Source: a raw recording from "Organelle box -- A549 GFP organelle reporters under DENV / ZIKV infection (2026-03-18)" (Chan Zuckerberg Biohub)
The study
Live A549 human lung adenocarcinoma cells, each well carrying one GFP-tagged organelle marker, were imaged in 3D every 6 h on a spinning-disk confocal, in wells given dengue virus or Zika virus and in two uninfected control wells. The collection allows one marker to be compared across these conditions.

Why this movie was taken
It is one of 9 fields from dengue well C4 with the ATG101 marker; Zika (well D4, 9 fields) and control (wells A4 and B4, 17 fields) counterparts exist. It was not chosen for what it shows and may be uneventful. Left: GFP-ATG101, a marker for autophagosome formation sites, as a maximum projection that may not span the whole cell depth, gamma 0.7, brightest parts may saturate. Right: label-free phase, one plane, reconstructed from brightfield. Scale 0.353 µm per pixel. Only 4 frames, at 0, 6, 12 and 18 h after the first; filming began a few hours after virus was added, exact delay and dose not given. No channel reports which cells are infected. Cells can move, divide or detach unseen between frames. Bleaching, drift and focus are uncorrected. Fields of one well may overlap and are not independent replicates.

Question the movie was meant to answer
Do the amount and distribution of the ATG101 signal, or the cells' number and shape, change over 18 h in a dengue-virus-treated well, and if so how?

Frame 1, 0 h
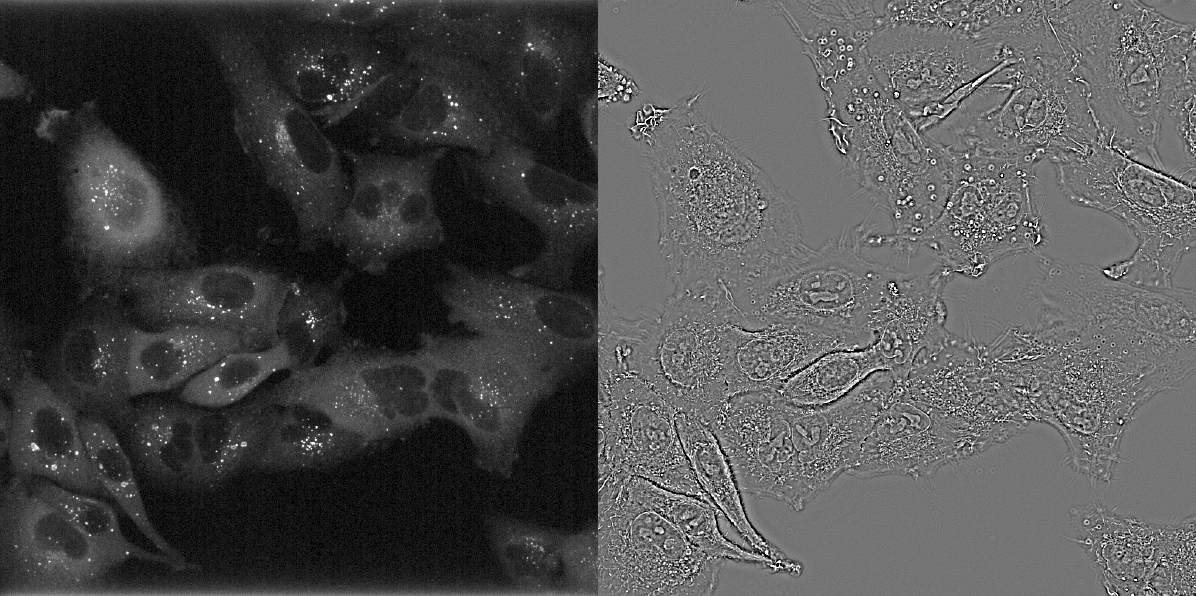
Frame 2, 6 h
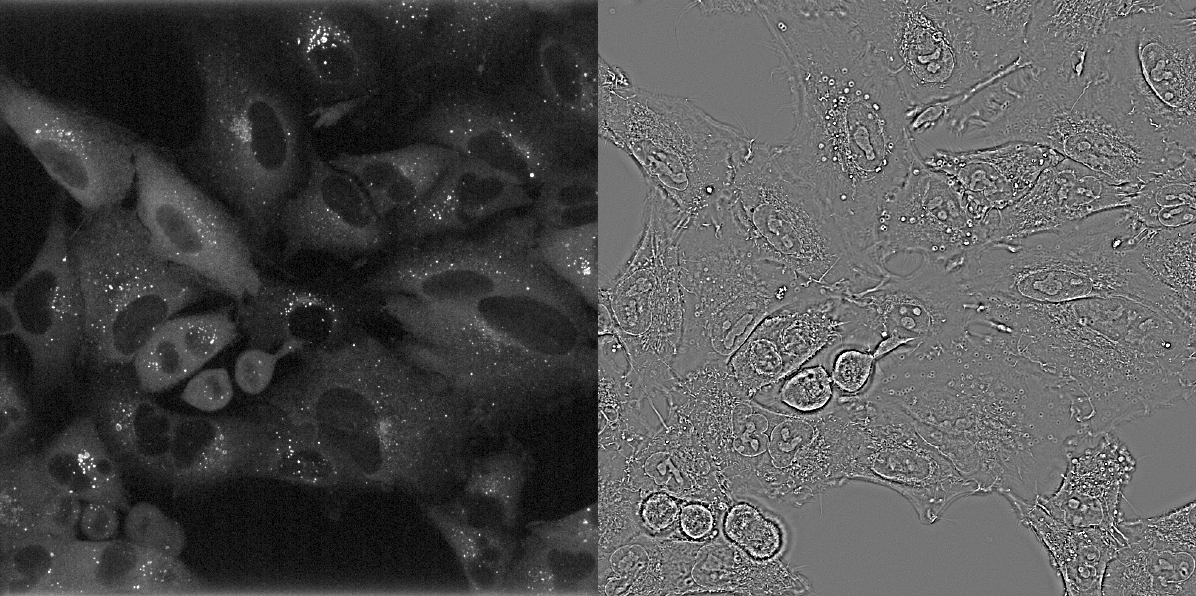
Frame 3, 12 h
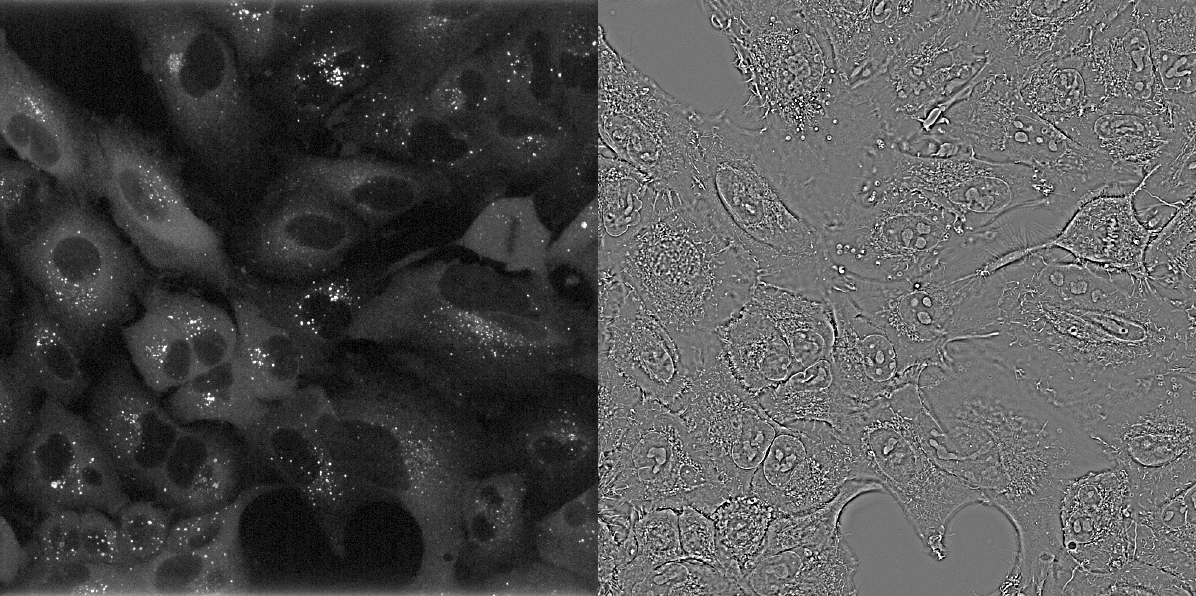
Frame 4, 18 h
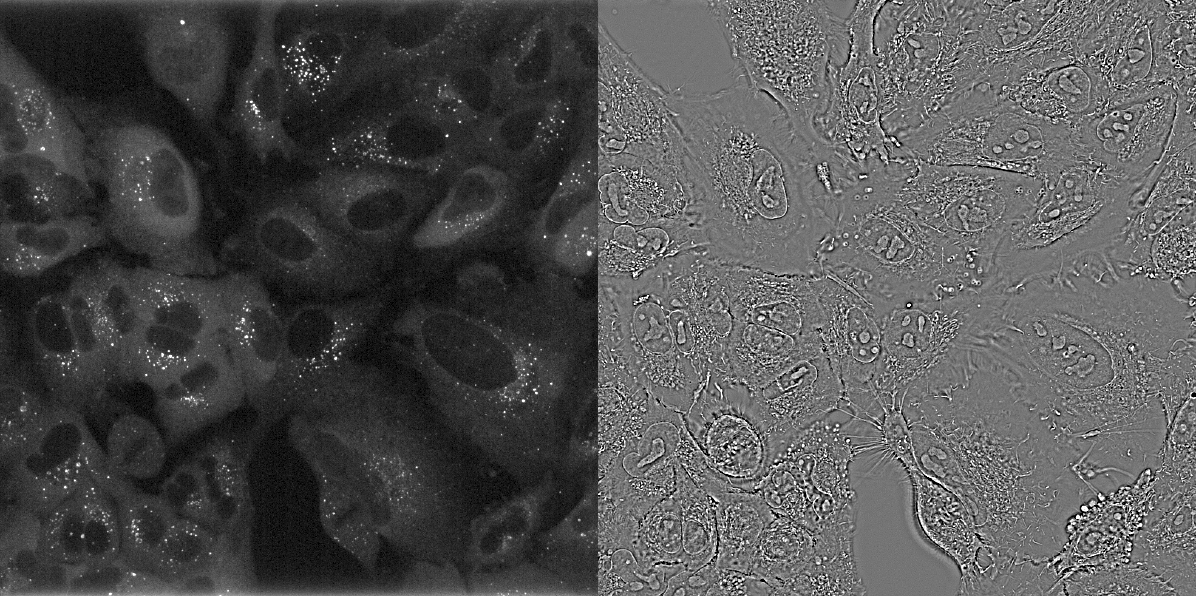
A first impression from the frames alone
Bright ATG101 puncta are scarce in rounded or mitotic cells and present in probable daughters before these have fully spread. Frames: three separate time points show rounded or metaphase-like cells with nearly even ATG101 and few bright puncta. At 12 h the compact lower-left cells already have puncta around their nuclei. Knowledge: reports conflict on whether autophagy initiation is repressed in mitosis. Inference: puncta may dissolve in mitosis and re-form early in G1, ahead of spreading. If the puncta were stable aggregates or lysosomal autofluorescence they should survive mitosis, so true loss would argue that many are dynamic assemblies. Dispersal in a tall cell or a projection that misses part of its depth could look the same.

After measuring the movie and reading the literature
Autophagy-start spots look fewer in dividing cells
In all 10 dividing or just-divided cells or pairs counted, bright ATG101 spots (places where autophagosomes may start) were fewer per cell than is typical of neighbours, but only 6 of the 10 clearly stayed low when equal areas were compared, so the images suggest, without proving, the already known pause of autophagy during cell division.

Two needed tests cannot be run: counting spots through the full cell depth, and watching one cell before, during and after division. A third, comparing equal areas, came out partly against the claim.

ATG101 belongs to the ULK1 complex, and its bright spots may mark places where autophagosomes start. The first reader thought dividing cells lose them and new daughters regain them before spreading.

Per cell, the loss is consistent: 10 of 10 dividing cells or pairs, 5 here and 5 uninfected, lie below their frame's interphase median. The 12 h metaphase cell has 4 spots against a median of 15, and the 18 h metaphase-like cell 1 against 14.5. But dividing cells cover little area. Against nucleus-centred disks of the same size, 6 of 10 stay clearly low by count and 4 of 10 also by summed brightness. Two are weak. Two late-division pairs at 6 h show no deficit at all. Random patches, and a lower threshold, shrink the contrast further. The claim I keep is narrow: 3 of 3 cells with a visible or dim chromosome plate are low by count, 2 of 3 by brightness. The third, uninfected, keeps four bright spots beside its plate.

The compact 12 h cells do have spots: 10-13 each, 4 of 4, somewhat below typical per nucleus yet dense for their area. That they are daughters is inferred.

The projection could have produced part of this. Digitally added in-focus spots were recovered 88-100% of the time, but strongly blurred ones only 0-15%, so spots above or below the slab would be lost. The flattened 12 h metaphase cell, with its sharp plate, is the best evidence that depth is not everything; it is one cell.

Dengue is not needed: uninfected wells show the same. The other dengue and Zika fields opened had no clear mitoses.

The likeliest cause, untested here, is the known mitotic brake. The nearest paper I opened, Odle and Cook, reports from ATG13 and WIPI2 puncta that autophagosome synthesis is repressed at mitotic onset and restored after division through CDK1. A review places reactivation at telophase. Other groups see fewer LC3 puncta but argue that flux persists, or that CDK1 phosphorylation of ULK1-ATG13 promotes mitotic autophagy. These images measure neither flux nor phosphorylation.

What remains new is small: an ATG101 example in A549 cells, predicted by the ATG13 work. Dissolution and re-formation were not seen. Full z-stacks of these same fields would settle the depth question.

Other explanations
1. Projection depth and rounding geometry: about 28% as the main cause, and a likely contributor to every rounded pair. FOR: spots blurred by sigma 3-4 px were recovered only 0-15% of the time; one rounded cell lies above the slab; the per-cell deficit of two 6 h pairs vanishes with equal areas. AGAINST: the flattened 12 h metaphase cell has a sharp plate and bright diffuse GFP, and is low even with equal area (4 of 26).
2. Redistribution or partitioning without loss: about 8%. FOR: bright spots persist in U2_3 metaphase; scattered puncta can leave the slab. AGAINST: summed signal 0.39 and 0.07 in the two main metaphase cells, against same-area medians of 1.39 and 1.11.
3. Stable aggregates or autofluorescence: about 3% for the bulk; could be the surviving bright spots. No untagged control.
4. Dengue effect: about 1%; uninfected wells show it, and infection is not reported per cell.
5. Some rounded cells dying, not dividing: possible for the blebbing U2_3 cluster and U1_3; not for cells with plates.

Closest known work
Nearest, opened: PMC7138195, Odle & Cook 2020 commentary. ATG13 and WIPI2 puncta, fixed and live, show autophagosome synthesis repressed at mitotic onset and restored after division, via CDK1. Same process and same complex. Different: ATG13 not ATG101, and a proper time-resolved test. What is left as new is only an ATG101, A549 example from sparse frames.
PMC6964153 (its Mol Cell paper): tried, not in the open collection, not read.
PMC5129964 (passages read): fewer LC3 puncta in early mitosis, but flux argued active; opposing reading, other marker.
PMC7282624 (passages read): CDK1 phosphorylates ULK1-ATG13 and promotes mitotic autophagy; ATG101 shows no gel shift.
PMC8414588 (passages read): review; autophagosomes fall from prometaphase until telophase, formation reactivated at telophase.
PMC5618533 (passages read): background on kinases.

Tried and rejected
- 'Rounded pairs are poor in puncta' as a general claim: dropped. With equal area, 2 of 3 main 6 h pairs show no deficit and the third is weak.
- Random-disk density: little or no deficit for several cells, none at threshold 0.03. These disks include lamella, so nucleus-centred disks were added; those still include the dark nucleus, which dividing cells lack, and so favour finding no deficit.
- Per-nucleus counting favours the opposite, since it compares whole spread territories (up to 70 px) with small footprints.
- Glow hiding in-focus spots: rejected by injection. Defocus: not rejected.
- Dengue specificity: rejected by controls.
- Following metaphase cells to daughters: not possible at 6 h gaps.
- One discrepancy: for U1_3, checks give 2 and 1 of 25 nuclei with as few; this does not alter the reading.

